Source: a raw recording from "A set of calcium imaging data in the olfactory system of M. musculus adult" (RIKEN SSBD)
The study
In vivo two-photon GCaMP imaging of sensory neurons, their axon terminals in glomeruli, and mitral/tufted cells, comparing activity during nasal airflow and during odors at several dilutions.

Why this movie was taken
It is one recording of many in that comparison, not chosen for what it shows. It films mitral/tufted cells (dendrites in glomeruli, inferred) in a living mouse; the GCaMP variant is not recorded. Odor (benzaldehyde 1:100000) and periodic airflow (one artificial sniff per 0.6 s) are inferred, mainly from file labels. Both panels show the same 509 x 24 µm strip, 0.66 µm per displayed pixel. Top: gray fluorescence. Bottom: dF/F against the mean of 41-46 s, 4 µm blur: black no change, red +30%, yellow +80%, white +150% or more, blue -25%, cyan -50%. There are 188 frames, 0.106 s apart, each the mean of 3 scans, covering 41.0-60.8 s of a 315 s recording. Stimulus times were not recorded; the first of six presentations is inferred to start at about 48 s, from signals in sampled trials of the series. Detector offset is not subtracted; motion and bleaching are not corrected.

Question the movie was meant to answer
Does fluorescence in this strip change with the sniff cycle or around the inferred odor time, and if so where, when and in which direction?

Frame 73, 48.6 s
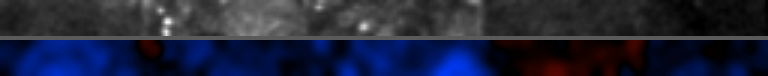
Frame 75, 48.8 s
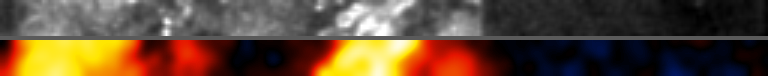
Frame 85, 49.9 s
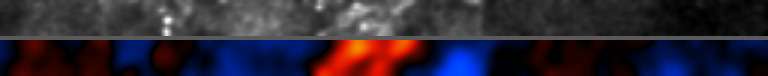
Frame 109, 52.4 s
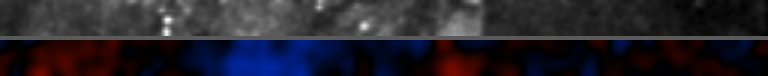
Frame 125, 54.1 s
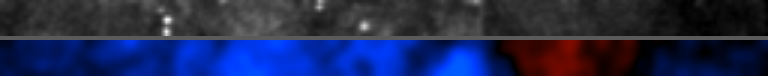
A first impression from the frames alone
One neighbour of the strongly driven patch loses a sniff pulse while the other keeps pulsing. Frames: after the two large pulses, the join patch's expected pulse at 50.1 s stops near its mean (about -1%, usually +17-21%). It falls to about -28% at 50.5 s and its pulses recover over about three sniffs (+5, +10, +15%). The central patch borders the same strongly driven patch on its other side, yet reaches about +25% at 50.2 s. Both neighbours had been mildly boosted (about +33% join, +45% center), so simple adaptation to its own boost does not readily explain why only the join patch fails. Known: stronger excitation of some mitral/tufted glomeruli goes with stronger suppression of others (PMC11908152). Inference: inhibition may be glomerulus-selective rather than set by distance, and it appears as the excitation ends. That delay is the least explained part.

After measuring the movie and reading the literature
One bulb patch briefly answers sniffs weakly
In the single odor presentation filmed, one patch of presumed smell-relay dendrites in a mouse answered the next three artificial sniffs too weakly and was nearly normal by the fourth, while the other patches that respond to sniffing showed no comparable drop; why it did so cannot be read from this movie.

What cannot be tested comes first: this is one patch in one odor presentation. The other five presentations, clean-air trials, sensory terminals and GABA block are not in the file, so recurrence and cause are open.

Patches of presumed mitral/tufted dendrites brighten once per artificial sniff, 0.6 s apart. Around 48.7 s two patches more than double for two sniffs. The join patch brightens mildly, then answers the next three sniffs with peaks of -0.01, 0.06 and 0.12, against 0.214±0.021 in 24 control sniffs; the fourth, 0.18, is nearly normal. With leave-one-out fitting 0 of 24 controls reach such a drop, and the raw gray values and a pre-odor-only template agree. The central patch, on the other side of the driven one, is normal or slightly raised. The observation stands.

Processing is unlikely to have made it. Each frame averages three scans, about 5.6 frames per sniff, which jitters the sampled peak, but that jitter is in the control range. Edge and dot are stable, the join is neither saturated nor clipped, and spill from the neighbour would brighten it. The strip is a single uncorrected plane, so a purely local depth change is not excluded.

Several results narrow the story. Pulse gain in the first failed sniff falls in other patches too, where the odor tail decays, so it is not specific evidence; the join's reduced gain in the second failed sniff is, and by the third only the level is low. A small area at x 138-152 dips slightly. A faint far-right patch is suppressed during the odor and nearly recovered when the join fails. The join's boost is partly spill, so its decline may begin during the second odor sniff, which weakens the 'delay' the reader stressed.

The cause is untested. The reader dismissed adaptation because both neighbours were boosted, but adaptation is receptor-specific and the boost is uncertain. Lost sensory drive is my first guess, because M/T calcium suppression usually came with reduced glutamate input; against it, the much more excited patches show no after-effect. Selective lateral inhibition remains open, though measured lateral effects lasted under 50 ms, against about 2 s here.

The nearest paper I opened is PMC8059884. What is left as new is a sniff-by-sniff loss and recovery of the airflow response after odor, in one patch, once. Glomerulus-selective inhibition itself is published (PMC6367436). The source paper could not be read and may plot this trial.

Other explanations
1. Selective interglomerular inhibition (the reader's idea), about 25%. For: one neighbour of the driven patch drops, the other does not; strong lateral inhibition is sparse and spatially unorganised (PMC6367436); another patch is suppressed during the odor. Against: mapped lateral effects lasted under 50 ms (PMC4801895), here about 2 s; the dip is deepest after most of the drive has fallen; glutamate imaging found little evidence for lateral suppression.
2. After-suppression inside the glomerulus or cell (periglomerular feedback, presynaptic GABA-B, after-hyperpolarisation), about 17%. For: follows an excess response in the same patch. Against: left and strong, excited far more, show none.
3. Response to falling concentration (PMC6397952), about 5%. For: matching timing. Against: known from spikes; nothing here tests it.
4. Chance fluctuation of one patch, about 5%. Against: 0 of 24 controls. For: only one event, and the patch was picked after looking.
5. Imaging or processing artefact, about 3%. Edge and dot stable; join pixels neither saturated nor clipped to black; other patches keep pulsing.

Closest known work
All opened and read as passages around search words, not in full.
NEAREST: PMC8059884. Same: glomerular M/T suppression over successive inhalations. Differs: measured mainly during odor; the passages read do not show the sniff-by-sniff recovery of an airflow pulse after odor. Left as new: that time course in one patch, once.
PMC11908152: suppression scales with excitation of other M/T glomeruli; awake, concentration series, no after-odor pulse loss in passages read.
PMC6367436: sparse, distance-independent lateral inhibition; optogenetic, spikes. Glomerulus selectivity is therefore already known.
PMC4801895: delayed self-inhibition and lateral inhibition, <50 ms.
PMC6397952: M/T spikes signal concentration drops between sniffs.
PMC6597857: clean-air inhalation can drive or suppress tufted cells; after-odor transients ascribed to leftover odor.
PMC4585128: peripheral habituation after 30 s odor, recovery over minutes.
PMC7335155: odor antagonism in sensory neurons.
PMC3610170: sniff-linked M/T glomerular calcium; no match in passages read.

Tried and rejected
Rejected as causes of the dip: shift at the join; a missed sniff, since other patches respond; ordinary variability, 0 of 24; a delayed rather than small pulse; template leakage from later frames, since the pre-odor fit agrees; gamma inversion, since raw values agree; saturation or black clipping; spill, which adds light; grading with distance, near and far halves both -0.14.
Withdrawn from my first draft: that the first-sniff gain of 0.53 shows a specific loss of the phasic pulse (gain also falls in patches with a decaying odor tail); that no other area dips at all (x 138-152 does, slightly); that the far-right patch recovers fully in the same sniff (it is at -0.017). Per-sniff values of a check had a phase-sign error and are not used.

